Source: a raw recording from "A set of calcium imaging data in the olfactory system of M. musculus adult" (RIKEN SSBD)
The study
The authors use in vivo two-photon GCaMP imaging in adult mice to record sensory neuron cell bodies, their axon terminals in olfactory bulb glomeruli, and mitral/tufted cells. They compare activity during nasal airflow (natural breathing, artificial sniffing or continuous flow) and during odors at several dilutions.

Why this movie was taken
It is one of many odor trials, here cinnamaldehyde (1:1000, inferred from the file name) in a tracheotomized mouse. GCaMP3 reports calcium in mitral/tufted cells, probably their dendrites in glomeruli (inferred). Artificial sniffing is one cycle per 0.6 s (inferred). Both panels show the same 509 x 509 µm field, 1.99 µm per pixel. Left: fluorescence, gray. Right: dF/F against the mean of 48-53 s; black no change, red +30%, yellow +80%, white +150% or more, blue -25%, cyan -50%. The 88 frames, 0.429 s apart, cover 39.9-77.3 s of an 81 s recording. Odor times are not recorded; onset near 55 s is inferred from signals in sampled trials of this series, so exact latency cannot be judged. Frames are 3-frame running means; dF/F is blurred by 4 µm, without detector offset subtraction. Motion and bleaching are uncorrected. Single sniffs are not resolved; fast flicker or banding may be aliasing.

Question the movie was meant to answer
Does fluorescence change around the inferred odor period, and if so where, in which direction and for how long?

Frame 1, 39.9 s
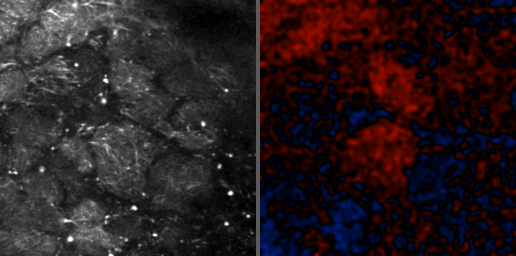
The tissue is the glomerular layer of the olfactory bulb, where mitral and tufted cells receive input from the nose. Their GCaMP3-filled dendrites probably form the rounded tufts, many around 100 µm across, with fine branches inside and darker gaps between them that would hold periglomerular cells, other processes and vessels. From other work, each glomerulus gathers axons from sensory neurons expressing one odorant receptor. Those axons release glutamate onto the tufts, while local interneurons inhibit both the terminals and neighbouring output cells. An odor should therefore raise calcium in some glomeruli and may lower it in others. Cinnamaldehyde will test which ones respond, while artificial sniffing, independent of the animal's own breathing because of the tracheotomy, provides rhythmic airflow that can itself drive sensory neurons.

Well before the inferred odor, the glomeruli are already unequal. A large central tuft, its neighbour and a broad group at one edge of the field sit modestly above their own 48–53 s level, by roughly 10–18%, while a few others sit 5–10% below. Because the differences follow glomerular outlines, they probably reflect ongoing or airflow-driven activity particular to each glomerulus; uniform bleaching would not produce both signs, though slow tissue movement could contribute.

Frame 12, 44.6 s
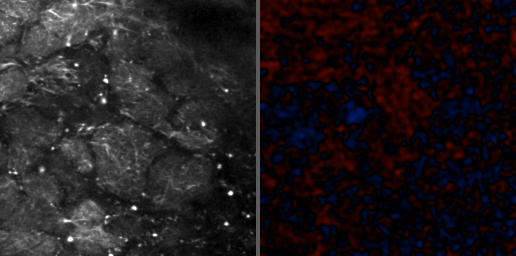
The glomeruli are fluctuating around their resting calcium before the inferred odor, so the earlier inequality was a brief state rather than a standing difference between them. Within about a second, the broad edge group and the central tuft's neighbour lose most of their excess, while the central tuft declines more gradually. Over the same second, a bright glomerulus near the opposite edge swings from slightly below its 48–53 s level to modestly above it, then fades. The edge group and neighbour rise weakly again around 42.9 s, and by 44.6 s most tufts are near their reference level.

The dendrites hold their positions, which makes large tissue movement an unlikely cause. Airflow-driven receptor input, together with spontaneous mitral/tufted bursts, could produce such small, reversible changes. The opposite timing at the two edges need not mean inhibition between glomeruli: each frame scan lasts much of a 0.6 s sniff, so they may be sampled at different sniff phases.

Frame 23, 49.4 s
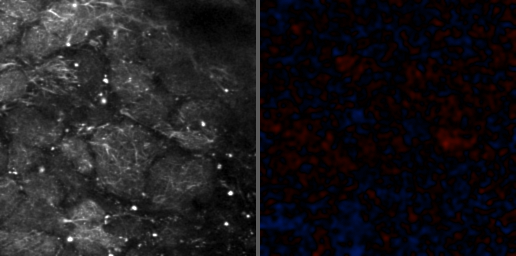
Individual glomeruli keep drifting up and down by less than about 10%, and no sustained response has begun. The large central tuft rises weakly around 46.3 s and is mostly back by 47.6 s, when the dim gap beside it begins a brief rise that peaks at 48.1 s. A small, streaky tuft on the far side of the central one sits slightly below reference until 48.5 s, then slightly above it at 49.4 s, while the bright tuft near one edge goes the other way, from weakly raised to slightly below.

Several tufts, including the central one, its neighbour, the bright one and the edge group, waver with a period near 1.5 s. That is the rhythm a 0.6 s sniff would take on when sampled at this frame rate, so part of this ongoing activity is probably airflow-locked. In other work, sensory terminals and mitral/tufted cells lock to sniffing even without odor [PMC7378796]. The glomeruli that do not share the rhythm may have weaker airflow drive.

The apparent quiet after 48 s is not evidence of settling, because these frames help define the reference. This range of fluctuation is what any cinnamaldehyde response must exceed or outlast.

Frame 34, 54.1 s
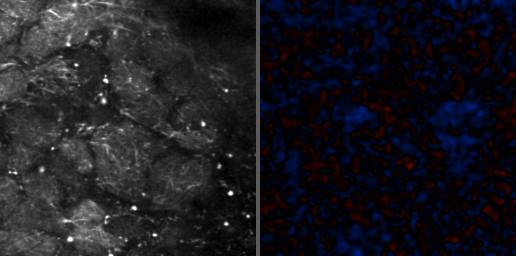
No sustained odor-like rise has begun. The large central tuft wavers by only about 3% either way, low at 50.2 s, high at 51.1 s, low again at 53.2 s and near reference at 54.1 s, no more than sniff-phase sampling or noise would give. The streaky tuft's rise, noted at 49.4 s, is mostly gone within a second, so it was another brief fluctuation.

The one change that may matter is a dip beyond the central tuft. The round glomerulus beside the streaky tuft, slightly raised at 51.1 s, falls below reference by 53.2 s and is about 6% low at 54.1 s, along with the streaky tuft and part of the glomerulus next to it. The dendrites hold position.

The mitral/tufted cells there have probably become less active, through weaker receptor input, a lull in spontaneous bursting or interneuron inhibition. Early odor suppression is possible, but with onset only inferred near 55 s, persistence is the test. A dip in a dim gap nearby comes and goes from 49.4 s and is about 8% deep by now; it is weaker evidence, since noise weighs more there.

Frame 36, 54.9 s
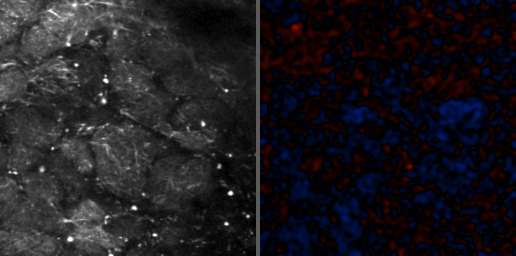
The round glomerulus beside the streaky tuft stays below reference through 54.5 and 54.9 s, so its mitral/tufted activity has now been reduced for well over a second, longer than most of the brief fluctuations noted so far. The loss is becoming confined to it: the streaky tuft, clearly low at 54.5 s, has largely returned by 54.9 s. Because the round tuft was already falling by 53.2 s, the dip is more likely a lull in its ongoing drive than cinnamaldehyde suppression, unless odor arrived earlier than inferred. The weaker dip in the dim gap also persists.

At 54.9 s, glomeruli along the far edge, opposite the bright tuft, rise weakly, as does tissue just beyond the round glomerulus, while several tufts toward the bright tuft's edge fall slightly. This could be the first receptor-driven excitation, but it appears in one frame, is no larger than earlier swings, and its broad split may reflect sniff phase during scanning. No clear odor response has begun.

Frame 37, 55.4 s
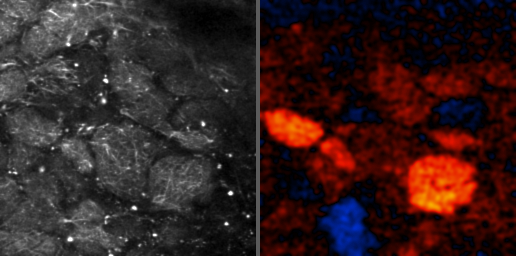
Mitral and tufted cells of a few glomeruli have switched abruptly into strong activity, the first change well beyond the earlier fluctuations and probably the start of the cinnamaldehyde response. GCaMP3 rises roughly 40–50% in the large round glomerulus bordering the central tuft and in an oval one across from it. The slender tuft beside the oval one and the streaky tuft rise by 20–25%, and the central tuft between them by less than 10%, within its earlier range. Such sharp borders fit receptor-specific input exciting sister dendrites together; within the round responder, patchiness suggests uneven recruitment. Frame averaging blurs the onset.

The bright tuft near the edge falls by about 13% at the same moment. Reduced receptor input or interneuron inhibition could explain this. The round glomerulus beside the streaky tuft was already low, so its dip is not clearly part of the response. The weak far-edge rise at 54.9 s did not foreshadow the main responders, which were then near or slightly below reference.

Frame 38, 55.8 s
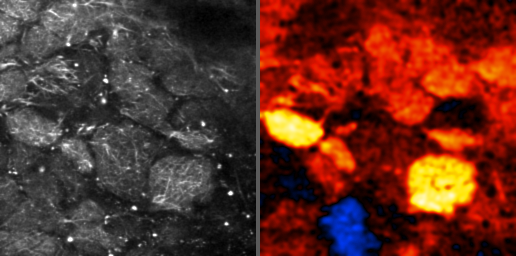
Cinnamaldehyde excitation, if that is what this is, has deepened and recruited many more glomeruli. Mitral and tufted dendrites in the large round and oval responders now reach roughly 80–110% above reference, and the slender and streaky tufts roughly 50–60%. Glomeruli across the far edge, barely raised at 55.4 s, now rise about 20–45%. Their later rise may reflect weaker or slower receptor input, or polysynaptic drive through external tufted cells, but line-by-line scanning during an abrupt onset could create a similar lag. The diffuse rise around them probably includes out-of-focus dendrites.

The response remains selective. The central tuft gains only about 13% beside its strongly active neighbour, part of which may be diffuse light, and the bright tuft is nearly 20% low, now for a second frame, which favours inhibition or lost drive over a brief fluctuation. The round glomerulus beside the streaky tuft returns close to reference, which further weakens suppression as the cause of its dip, though stray light from active neighbours could mask a remaining loss.

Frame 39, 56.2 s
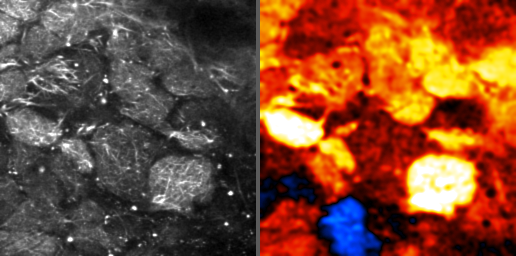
The excitation is still building: sister mitral and tufted dendrites have gained more calcium in nearly every recruited glomerulus. The large round and oval responders reach about 150% above reference, while the strongest far-edge tufts roughly double to 75–95% and the slender and streaky tufts reach about 80%. Repeated receptor input over successive sniffs, with glutamate spillover and external tufted drive, could sustain this climb; GCaMP3's slow rise and frame averaging stretch it too. The far-edge rise now clearly follows glomerular borders, so out-of-focus light alone cannot explain it.

Next to the oval, a glomerulus with coarse dendrites has climbed from about 27% to 56%, its thick branches gaining most. They may be the more active cells, or simply less diluted by background. A bright punctum among them hardly changes, which argues against a gain shift.

The bright tuft falls further, to roughly 25% below reference, deepening as excitation grows. This timing fits odor-linked lateral inhibition, but lost receptor drive is at least as likely: in other work, suppressed mitral/tufted calcium was nearly always matched by less glutamate arriving in the same glomerulus [PMC8059884]. The central tuft is now up about 19%, weak beside its neighbours but above its earlier swings.

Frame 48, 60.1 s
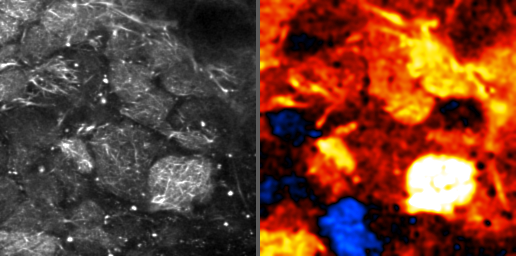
The odor response is splitting into glomeruli that hold their activity and others that lose it. The oval's mitral and tufted dendrites peak around 56.2–56.7 s, halve within about a second, reach reference by about 59.2 s and dip slightly below it by 59.7 s. Meanwhile the large round responder, past a peak of roughly 190% near 57.1 s, is still near 160%, and the slender tuft stays near 80–90%, so odor removal alone cannot explain the oval's collapse. Its fall, halving in roughly half a second, is about what GCaMP3 unloading would give, suggesting that firing nearly stopped. Receptor-neuron adaptation or depolarization block, or delayed interneuron inhibition, could do this; the undershoot implies that ongoing drive is also lost. A thin dendrite at the oval's border stays raised, so it probably belongs to other cells.

Most other tufts adapt partway. The far-edge group peaks around 56.7–57.1 s and sheds roughly 30–50% of its gain by 60 s, and the streaky tuft falls from about 90% to 40%. A corner glomerulus near the bright tuft joins late, peaking only around 58–59 s, and persists. The central tuft peaks weakly at about 27% near 57 s and slips below 20%. The bright tuft remains about 25% low, so its suppression is sustained. The round glomerulus beside the streaky tuft slips back to reference from 57.5 s while its surroundings stay raised, which leaves weak suppression there possible.

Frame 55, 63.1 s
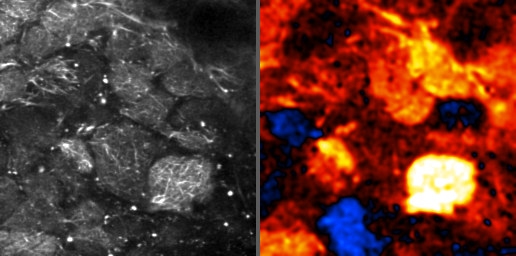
The odor response has entered a slowly sagging plateau, with most excited mitral/tufted cells still firing but progressively less. The large round responder slips from at or above 150% to just below it across much of its interior, while its lower border stays saturated. The far-edge group, coarse dendrites and corner glomerulus also lose calcium gradually, and the slender tuft loses only a little. GCaMP3 should fall substantially within 3 s if firing stopped, so input is probably continuing, weakened by receptor-neuron adaptation or growing inhibition; bleaching may contribute.

The bright tuft stays about 25% low and the oval remains below reference, so the oval's collapse was lasting. The round glomerulus beside the streaky tuft nearly recovers by 61.4 s, then falls more widely from 62.3 s. Fading stray light from active neighbours could be exposing a loss, but its fluctuating course, and its dip before the odor, still leave suppression uncertain.

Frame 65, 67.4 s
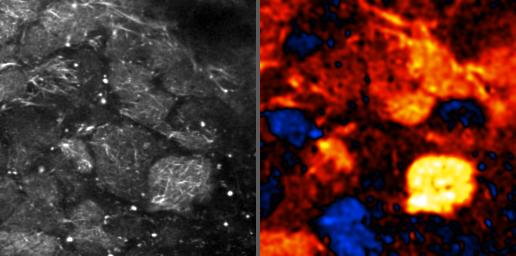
The excited mitral/tufted cells keep losing calcium slowly until about 66.6 s; by 67.4 s a few then fall faster. The large round responder slips from about 120% to 105% above reference, with only part of its lower border still near saturation, and the slender tuft drops from about 70% to 55%. The corner glomerulus, having sagged to about 37%, does not share this step, and most of the far-edge group changes little. Weakening odor input could begin this, but so short a change cannot yet be separated from a sniff-phase effect.

Decay is not uniform: the tuft at the inner border of the far-edge group, beyond the central tuft, holds near 45–55% while its neighbours fade, so its receptor drive probably adapts less. A small tuft between the oval and the corner glomerulus even gains slowly, from about 8% to 14%, as if recruited late.

Suppression outlasts most of this sag. The bright tuft stays about 20% low until 67.0 s, then lightens to about 15%; the oval sinks a little further, and a small patch beyond the coarse dendrites is slightly below reference from 64.4 s onward. That late loss could be slow inhibition or waning stray light. The round glomerulus beside the streaky tuft partly recovers around 64 s, then dips again, so its status remains uncertain.

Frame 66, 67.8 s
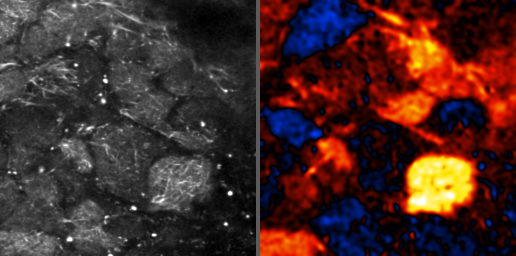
Excitation keeps waning, and part of the far-edge group now drops below reference. Beside the coarse dendrites, the late loss spreads in one step from the small patch to a whole neighbouring expanse, about 10–20% low, while mitral/tufted dendrites farther along the group stay raised. Its sharp edge follows tuft borders, which favours reduced activity over fading stray light alone. These cells were recruited earlier, so losing odor input while interneuron inhibition lingers could carry them below baseline, as could a post-odor pause in receptor-neuron firing.

The bright tuft moves the other way: its loss shrinks toward one side and lightens from about 15% to 7%, as if lost drive were returning or inhibition lifting. The slender tuft loses more calcium, and the central tuft settles around reference. The large round responder is near 100%, so its input or slow calcium clearance outlasts the others. A dendrite bordering the central tuft gains instead, from about 22% to 39%, so its cells have just become more active. So many glomeruli changing together, in both directions, suggests odor withdrawal. The same step falls at this time in two repeat trials, which makes a chance sniff-phase effect unlikely, although valve times are unrecorded.

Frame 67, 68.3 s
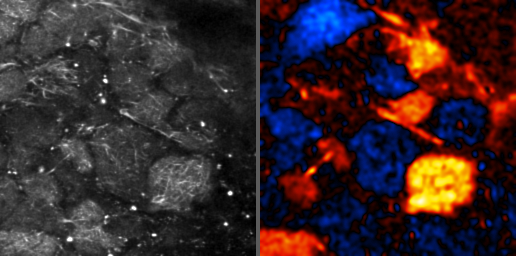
Odor excitation is giving way to a patchwork of below-reference activity, as expected if cinnamaldehyde is clearing, although its end is unrecorded. The far-edge expanse deepens to roughly 25–30% below reference, so its loss was not a one-frame effect. A tuft between two still-raised glomeruli and the central tuft also turn about 10% low across most of their outlines. Since the central tuft had gained only weakly from the odor, fatigue of its own odor input is a poor explanation; loss of ongoing drive or spreading interneuron inhibition fits better.

The round glomerulus beside the streaky tuft now dips across most of its area as excitation just beyond it falls to about 10–20%. Fading stray light may help uncover this, but the cells themselves are probably less active. By contrast, the bright tuft is nearly back to reference, so its suppression is lifting. The large round responder drops from about 100% to 75%, still the strongest, and the slender tuft halves to about 20%. The dendrite bordering the low central tuft climbs further, to about 55%, so it probably belongs to other, newly active cells.

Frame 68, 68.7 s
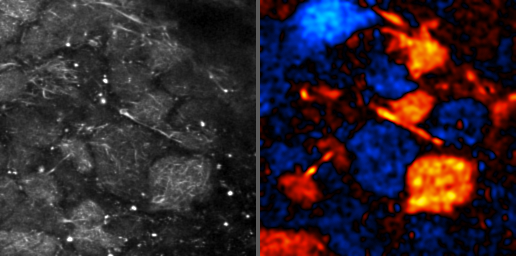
The mitral/tufted population keeps moving from odor excitation toward below-reference activity, but individual dendrites do not all follow. The far-edge expanse loses more calcium, reaching roughly 35–40% low at its core, and mild loss now spreads into the dim tissue between it and the coarse dendrites. The central tuft and the tuft between two raised glomeruli stay low for a second frame, making reduced activity there more convincing. Lingering interneuron inhibition or a pause in receptor input could explain these losses, and waning stray light may contribute to the diffuse one.

Within the coarse-dendrite glomerulus, a few thick processes hold or gain slightly as their surroundings fall. The dendrite bordering the central tuft rises to about 75%, more than tripling since 67.4 s over four frames, so its cells have probably switched on as the odor response wanes. The small tuft between the oval and the corner glomerulus is up too, to about 25%. The oval moves from about 11% low almost to reference, the first reversal since its collapse. The large round responder falls to about 55%, its faster decline consistent with lost input and slow calcium clearance.

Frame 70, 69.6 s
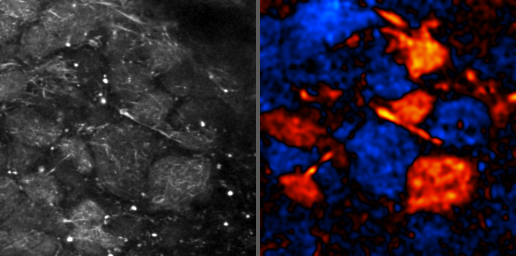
The odor excitation is draining faster from its strongest glomerulus while the oval, silent since its collapse, switches back on. In the large round responder, mitral/tufted calcium falls from about 54% to 31% above reference in under a second. This is quicker than its earlier sag, as expected if input has largely stopped and GCaMP3 is decaying. The corner glomerulus loses its remaining excess, from 26% to slightly below reference, but the thin dendrite bordering the central tuft stays near 70%, so its cells are still driven.

The oval, still just below reference at 68.7 s, rises within its own borders to about 10% and then 17%. Rebound as inhibition lifts, receptor neurons recovering from adaptation or block as odor leaves, or a spontaneous shared burst could explain this; it is no larger than pre-odor swings, but it follows the field-wide decline by about a second and does so in two repeat trials, which argues against a chance burst.

The far-edge expanse eases at its core to about 25–30% low, while mild loss spreads around it. The central tuft stays low, about 13%, so the oval's return is local, not part of a general recovery.

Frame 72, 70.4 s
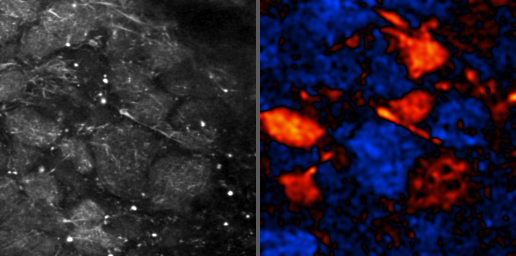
The oval has turned into a strong late responder while the main odor response runs down. Its mitral/tufted dendrites reach about 26% at 70.0 s and 41% by 70.4 s across the whole tuft, now beyond any pre-odor swing. Shared receptor input or a synchronized burst would fill one glomerulus this way. These cells fired at odor onset, fell silent and sat below reference through the rest of the response, so they may be rebounding from inhibition or regaining receptor input as the odor clears, an off-like response if odor has ended. Because repeat trials show it at the same time, a spontaneous burst is unlikely.

The large round responder falls from about 31% to 10%, leaving a mesh of raised processes with gaps at reference, consistent with GCaMP3 decay after input largely stops. The corner glomerulus goes further, dropping to about 15% below reference over the last two frames, an undershoot suggesting lost baseline drive or lingering inhibition. The dendrite bordering the central tuft also wanes, to about 54%, so its gain has passed its peak.

The far-edge expanse recovers to about 10% low, but the central tuft remains about 13% low.

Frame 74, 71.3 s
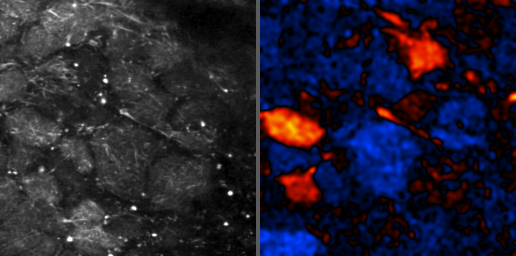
Most of the remaining odor excitation is draining away, while the oval still holds its late gain and creeps upward. Its mitral/tufted calcium, about 41% above reference at 70.4 s, reaches roughly 46% while other tufts fall, so its drive must be its own. It has now climbed for more than 2 s, longer than most pre-odor fluctuations, which strengthens the case for a rebound or off-like response.

Across the bordering dendrite from the central tuft, a neighbouring tuft loses calcium rapidly, from about 28% to 16% by 70.9 s and 9% by 71.3 s. Such a fall suggests its cells have nearly stopped firing and GCaMP3 is unloading calcium. The dendrite itself declines more slowly and is still near 36%, supporting the earlier guess that it belongs to different cells.

The large round responder keeps only scattered, slightly raised processes. The far-edge expanse has nearly recovered, to about 5% low, so its loss lasted only a few seconds. The central tuft, about 15% low, and the corner glomerulus, about 20% low, do not follow: suppression, or lost baseline drive, is outlasting much of the excitation around them.

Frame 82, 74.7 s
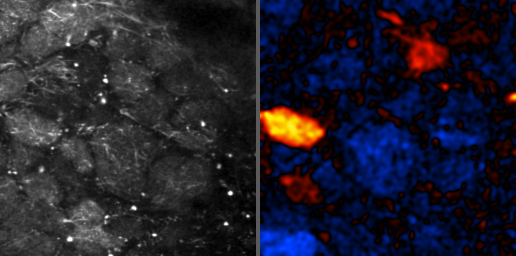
The oval has gone from climbing to a sustained high state while the rest of the odor excitation dies away. Its mitral/tufted calcium rises from about 46% to 67% above reference by 73.4 s, then holds there. GCaMP3 would fall within that time without continued firing, as it did in this same glomerulus within two seconds of its first peak, so these dendrites are still being driven, now about 6 s after the glomerulus began to switch back on. That is long for a simple rebound from inhibition; delayed or renewed receptor input, or a self-sustaining network of sister cells, now seems at least as likely. It follows the field-wide decline closely here and in repeat trials, but without valve times it cannot be tied to odor offset.

The raised far-edge tuft falls gradually to about 20–25%, and the small tuft between the oval and the corner glomerulus to about 10%. The dendrite bordering the central tuft decays nearly to reference. The far-edge expanse is back at reference. The large round responder reads about 4% low, no more than much of the field, so it shows no clear undershoot of its own. The central tuft lightens only slightly, to about 11% low, and the corner glomerulus stays about 20% low, so its reduced activity shows no recovery.

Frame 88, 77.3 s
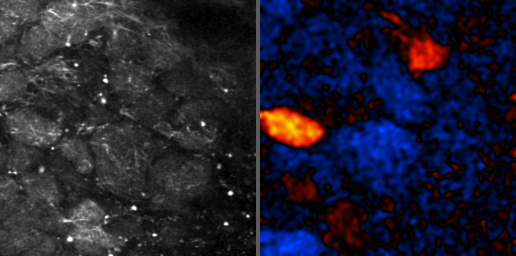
By the end of the movie, the odor response is largely over but the glomeruli have not settled back to a common resting state. The oval's mitral/tufted dendrites keep firing, fluctuating around 60–72% above reference until 76.8 s. They read about 53% in the very last frame, but one frame cannot show that their drive is ending. The raised far-edge tuft holds near 20–25% and perhaps gains slightly, so two glomeruli at least stay active well after the rest.

The tuft across the bordering dendrite from the central tuft has drifted to about 10% below reference by 76 s and stays low, an undershoot after excitation. The large round responder is within about 4% of reference, whereas the central tuft is still 10–13% low and the corner glomerulus about 20% low. Lingering inhibition or lost ongoing drive could explain these losses; slow bleaching may contribute, but cannot explain such glomerulus-by-glomerulus differences. The bright tuft, long suppressed during the odor, rises weakly at 77.3 s, though only in this last frame.

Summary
Each glomerulus gathers axons from sensory neurons sharing one odorant receptor, so sister mitral/tufted dendrites often rise together, although in other work sisters can also differ [PMC5890244]. From 39.9 to 54.9 s, glomeruli fluctuate individually, by up to about 18% at first and under about 10% later; in several the wavering fits aliased sniffs. At 55.4 s the large round responder and the oval jump by 40–50%, and by 56.2 s many glomeruli are recruited. The round responder peaks at roughly 190% near 57 s, sags to about 120% by 66.6 s, then drains to near reference by 71 s. The bright tuft falls about 25% from onset and recovers near 68 s. The oval collapses by about 59 s, stays slightly low until 68.3 s, then reactivates to 60–70% and is still raised at 77.3 s. A second field-wide change at 67.4–68.3 s drives many glomeruli down together and some dendrites up. The central tuft, weakly excited at first, ends 10–15% below reference.

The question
Yes, fluorescence changes around the inferred odor period, in specific glomeruli and in both directions. Excitation begins at 55.4 s in the round responder and the oval, spreads to the far-edge group by 55.8–56.2 s, and mostly drains by 71 s. Suppression of the bright tuft lasts about 12–13 s. Below-reference patches appear from 67.8 s; the far-edge expanse recovers within about 5 s, while the corner glomerulus and central tuft stay low to the end. The location, direction and duration are clear, and two repeat cinnamaldehyde trials of the same field give nearly the same map and timing, including both field-wide steps about 12.5 s apart. This makes spontaneous activity an unlikely cause and suggests that odor left near 67–68 s. Without valve times or a blank trial, the movie cannot give latency, prove that the second step is odor offset, or separate the odor from any other change delivered with it.

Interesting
1. The oval is excited, silenced and excited again within one trial (55.4, 63.1, 69.6, 77.3 s), and does the same in both repeats, so the sequence is locked to the trial. Receptor-neuron block or adaptation might be relieved as odor clears, or inhibition released. The mechanism is not shown. Log valve times, lower the concentration, image receptor terminals in the same glomerulus, and block GABA receptors locally.

2. The bright tuft loses calcium from the first response frame and recovers at the second step. Lateral inhibition is the familiar explanation, but in other work suppressed mitral/tufted calcium was nearly always matched by reduced glutamate input [PMC8059884]. The central tuft's later 10–15% loss raises the same choice, and it recurs in both repeats. Image glutamate and calcium together in these glomeruli.

3. A thin dendrite bordering the central tuft switches on as the odor response wanes, from about 22% at 67.4 s to 76% at 68.7 s, and fades by 75 s. Another, leading into a small raised tuft, is different: it has been steadily raised during the response and only becomes conspicuous as its surroundings fall. They may be primary dendrites of a few cells, but their identity is a guess. Trace them through a z-stack to their cell bodies, image those faster, and label sparsely.

